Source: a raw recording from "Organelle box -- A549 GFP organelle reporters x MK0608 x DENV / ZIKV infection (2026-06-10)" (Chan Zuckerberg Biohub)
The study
Live A549 human lung adenocarcinoma cells carrying one GFP organelle marker and one mCherry virus reporter are imaged in 3D every 6 h on a spinning-disk confocal, uninfected or infected with dengue or Zika virus, with MK-0608 (an inhibitor of viral genome replication) or DMSO vehicle.

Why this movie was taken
It is one of 16 fields of the Zika plus MK-0608 (30 uM) condition for this marker; the others are uninfected with DMSO, uninfected with MK-0608, and Zika with DMSO. Top left: GFP-TOMM20 (mitochondrial outer membrane), a maximum projection that may not span the whole cell depth. Top right: label-free phase, one plane. Bottom left: mCherry pAL17, a ZIKV translocation sensor; from general knowledge, such sensors are anchored in the endoplasmic reticulum and move into the nucleus once cut by the viral protease. Bottom right: merge, GFP green, mCherry magenta. Four frames at 0, 6, 12 and 18 h after the first; filming began a few hours after virus addition, dose not given. 0.352 µm per pixel. Gamma 0.7, fixed contrast, bright parts can saturate; no bleaching, drift or focus correction. Cells can move, divide or detach unseen between frames.

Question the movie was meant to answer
In Zika-exposed cells given MK-0608, what do the mitochondria, the sensor's location and the cells do over 18 h, if anything changes?

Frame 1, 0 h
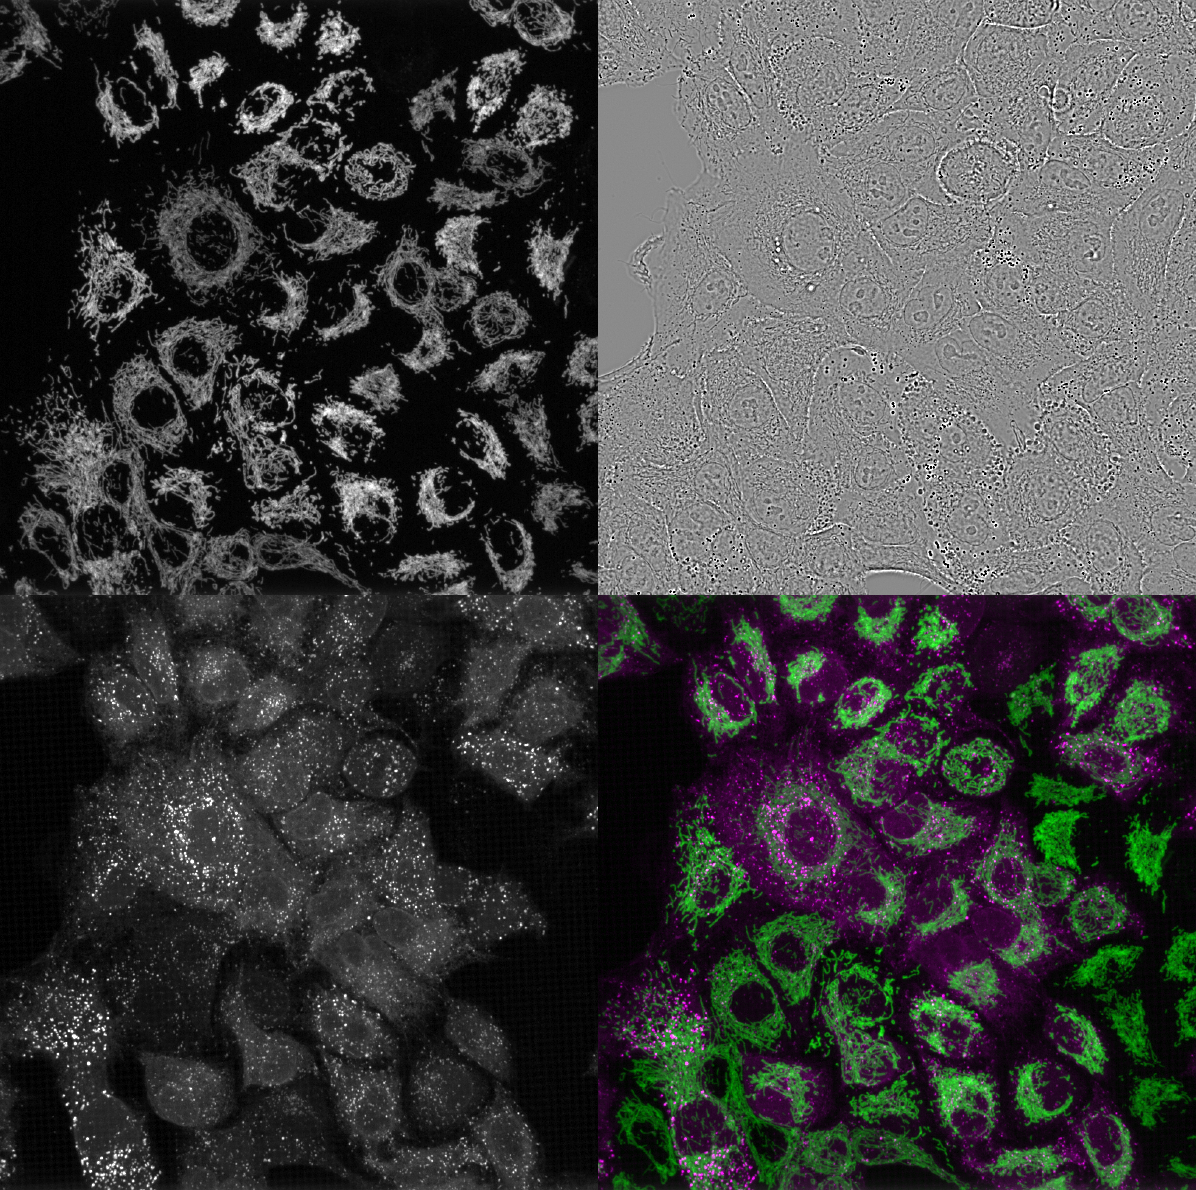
These A549 lung epithelial cells carry two reporters that follow different parts of a possible infection. GFP-TOMM20 marks the mitochondrial outer membrane, whose network is shaped by fission, fusion and transport along microtubules. The mCherry sensor reports viral protease. In flaviviruses, the incoming RNA is translated at the ER into a polyprotein that includes the NS2B-NS3 protease, and NS5 then copies the genome. MK-0608 is a nucleoside analogue that, once phosphorylated, stops NS5 from extending RNA. If it works, protease should stay too scarce to send much sensor into nuclei, and the mitochondria should be spared any changes that depend on replication.

For now the cells look healthy and show no clear sign of protease activity. They form a spread sheet with a cell-free gap along one edge, and phase shows intact nuclei with nucleoli. Mitochondria are mostly threadlike, encircling the nucleus in some cells and gathered to one side in others, with short pieces at the periphery. Sensor level varies widely between cells, as a diffuse haze plus puncta, probably lysosomes or aggregates, and no nucleus clearly outshines its cytoplasm. One rounded cell may be nearing division or loosely attached. Without the untreated Zika wells, early infection and blocked infection look the same here.

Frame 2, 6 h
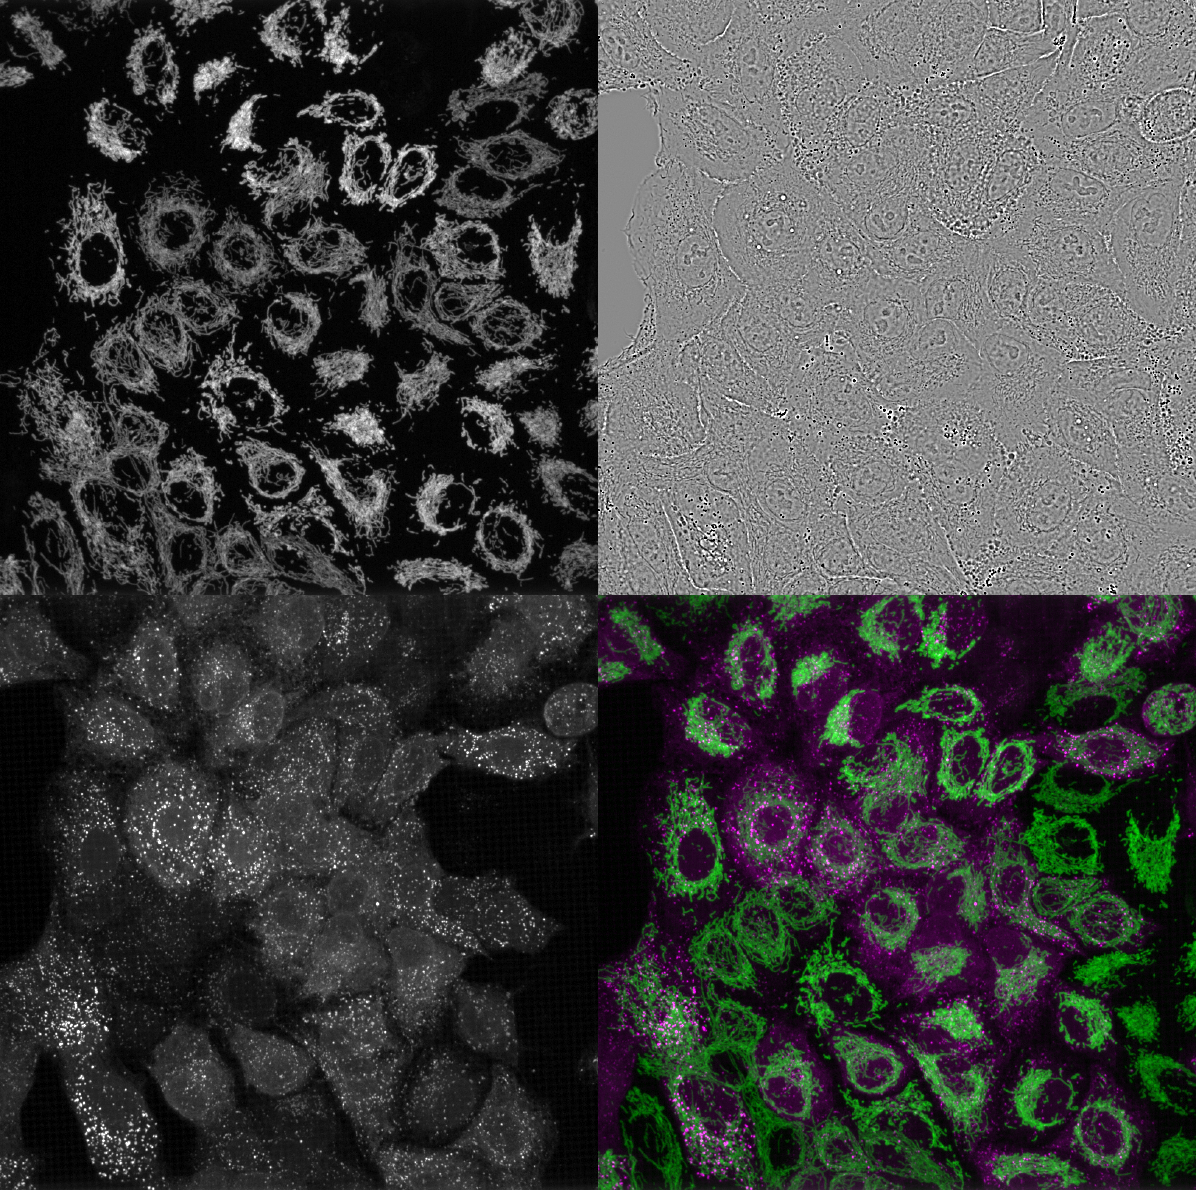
The cells are still cycling and moving, so neither the virus nor the drug has visibly stopped growth. The rounded cell noted earlier was probably nearing division: near its position now sit two spread cells side by side with matching, ring-like mitochondria. The large cell with many perinuclear sensor puncta also seems to have divided, since two smaller neighbours there both carry such puncta, as expected if vesicles are shared out at mitosis. Both divisions fell between frames, so the lineages are inferred. Another cell has newly rounded up near the field's edge, and sheet cells have advanced into the gap.

Mitochondria remain mostly threadlike in the probable daughters. In other cells, mitochondria fragment for mitosis and fuse again afterwards, which would fit. The sensor still fills cytoplasm and puncta without clear nuclear enrichment; the newly rounded cell's even glow probably reflects its shape. This fits blocked replication, but also slow or sparse infection.

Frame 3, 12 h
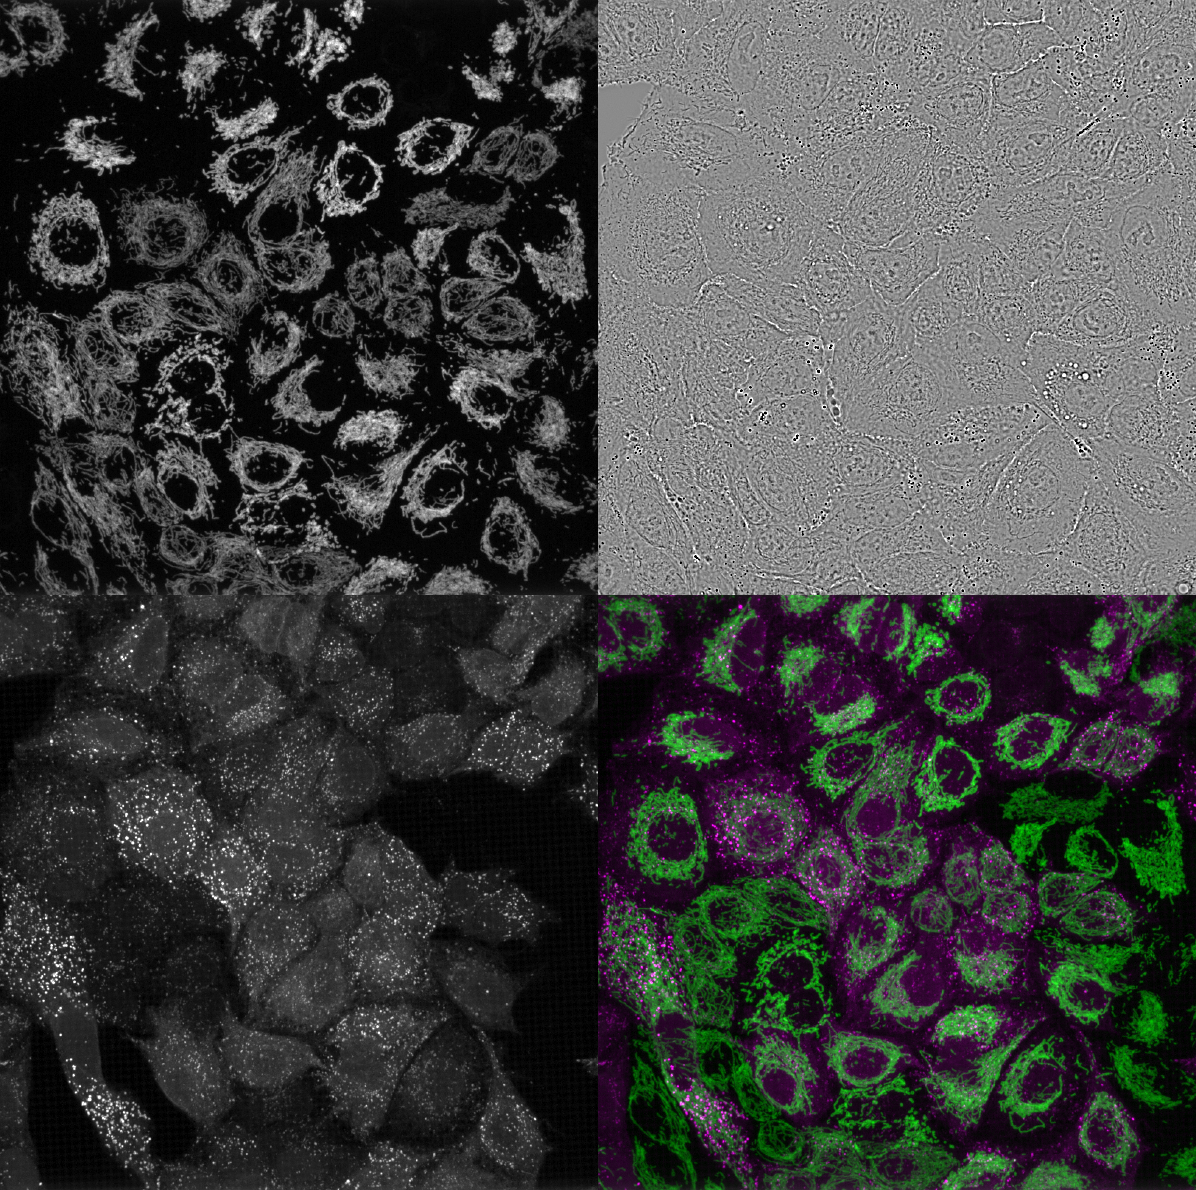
The cells keep dividing and moving, and the sensor gives no convincing sign of protease activity. Near the center, four small cells with compact mitochondrial networks lie clustered where there were fewer, larger ones, probably after one or two divisions. A sensor-bearing cell toward the field's edge has likely divided too, into two adjoining puncta-bearing cells. The earlier pair with ring-like mitochondria has probably separated. No rounded cell remains near the edge; it may have divided or moved, which 6 h sampling cannot settle. Migrating or spreading cells have nearly closed the gap, to under a tenth of its 0 h area.

Most mitochondria stay threadlike. One cell keeps the short, thick mitochondria it had at 6 h, now around two nucleus-sized spaces, suggesting recent division or two nuclei. A second cell nearby also has short, partly granular mitochondria. Sensor is dim in both, so infection cannot be ruled in or out, and stress or cell-to-cell variation could do the same. Elsewhere, sensor remains diffuse and punctate without clear nuclear enrichment. In an untreated Zika field, more than a dozen nuclei are already bright by now, so MK-0608 is probably holding replication back here, rather than the virus simply being too sparse.

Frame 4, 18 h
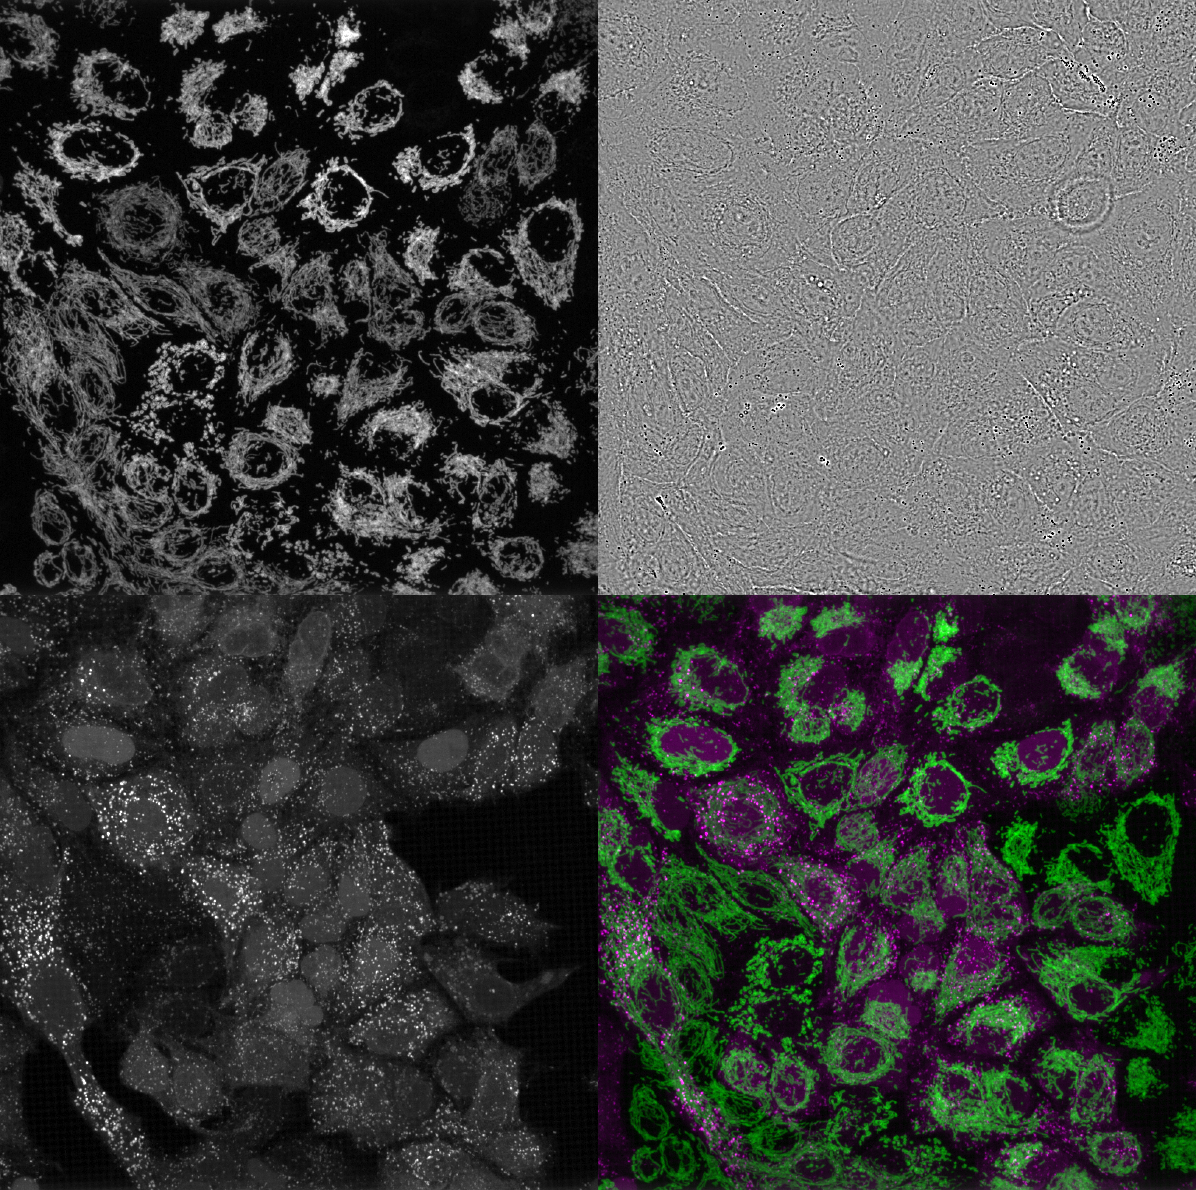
Viral protease now appears active in a minority of cells, despite MK-0608. In at least five cells the sensor fills a smooth oval about 1.6 to 2.5 times brighter than the adjoining cytoplasm, and where mitochondria ring the oval it clearly marks the nucleus. A few more look similar, including one lobed nucleus. Three of these nuclei, followed from 12 h, were about as bright as their cytoplasm then and have gained 60 to 70% since, while the cytoplasm stayed level or dimmed, as expected if cleavage moves sensor into the nucleus. Two of the three are probably the sisters with ring-like mitochondria, so their mother may already have been infected. Three uninfected fields show no comparable nuclei, which argues against simple leakage, and an untreated Zika field had many, brighter ones by 12 h. The drug therefore seems to delay and weaken protease activity rather than abolish it. Either some replication escapes or incoming RNA alone yields enough protease.

Mitochondria in the sensor-positive cells are not grossly fragmented. The cell with short, thick mitochondria now has rounder, more granular ones, and the second cell's are further broken up, yet the nuclei in both stay as dim as their cytoplasm. Fragmentation therefore does not track the sensor and may reflect stress. New small pairs suggest further divisions, one cell with little sensor has rounded up, and the gap has closed.

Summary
These A549 cells show two readouts: GFP-TOMM20 outlines mitochondria kept in shape by fission, fusion and microtubule transport, and the sensor should release mCherry into nuclei once viral protease cuts it, as a similar reporter does in Zika-infected A549 cells [PMC5850402]. MK-0608 should block NS5 from copying the genome, which limits protease to what the incoming RNA can encode.

At 0 h mitochondria were mostly threadlike and no nucleus clearly outshone its cytoplasm; sensor lay in a diffuse haze and puncta. By 6 h a rounded cell had probably divided into a pair with matching ring-like mitochondria. More small clustered cells at 12 h suggest continued division, and cells had nearly closed the gap in the sheet, which was gone at 18 h. Sensor location changed late: between 12 and 18 h at least five nuclei became 1.6 to 2.5 times brighter than their cytoplasm, probably through protease cleavage. Most mitochondria stayed threadlike, but two cells had short mitochondria by 12 h that were more broken up or granular at 18 h.

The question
Over 18 h most cells keep threadlike mitochondria and cytoplasmic sensor, and the sheet keeps dividing and spreading, with no obvious widespread death, though cells could be lost unseen. Nuclear sensor appears only between 12 and 18 h, in a minority; a second field of this well shows the same late onset. In one untreated Zika field, nuclear sensor begins by 6 h, is widespread and brighter by 12 h, and many cells have short, granular mitochondria at 18 h. Three uninfected fields, two with the drug, show no comparable nuclei. MK-0608 therefore probably delays and weakens protease activity, and spares most mitochondria, without abolishing infection. The movie cannot say whether the positive cells escaped the drug or only translated incoming RNA. A few fields also cannot give the size of the effect, which needs counts across all fields and replicate wells.

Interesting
Mitochondria fragment in two cells without nuclear sensor, while the sensor-positive cells keep theirs connected. Stress is possible, and so is drug toxicity, since 2'-C-methyl nucleotides can stall mitochondrial RNA polymerase [PMC3499576]. A few cells in an uninfected MK-0608 field also have coarse, granular mitochondria, one group from its first frame, so infection is not required. Dim sensor could still hide infection, which fragments mitochondria in other cell types [PMC7785723]. Count such cells in both uninfected wells and stain for viral protein.

Two sensor-positive nuclei probably belong to the sisters born between 0 and 6 h. Both gained nuclear sensor in the same interval, which would fit infection inherited from one mother cell. Confidence is moderate, because the lineage is inferred across 6 h gaps. Image every 30 min and compare sister pairs with unrelated neighbours.

In the sensor-positive cells the diffuse cytoplasmic haze stays level or dims as the nucleus brightens, but puncta persist around it. Cleavage may draw on the membrane-bound pool and leave puncta untouched, as would fit sensor trapped in lysosomes or aggregates. That is a guess; a protease-resistant sensor and a lysosome marker would test it.

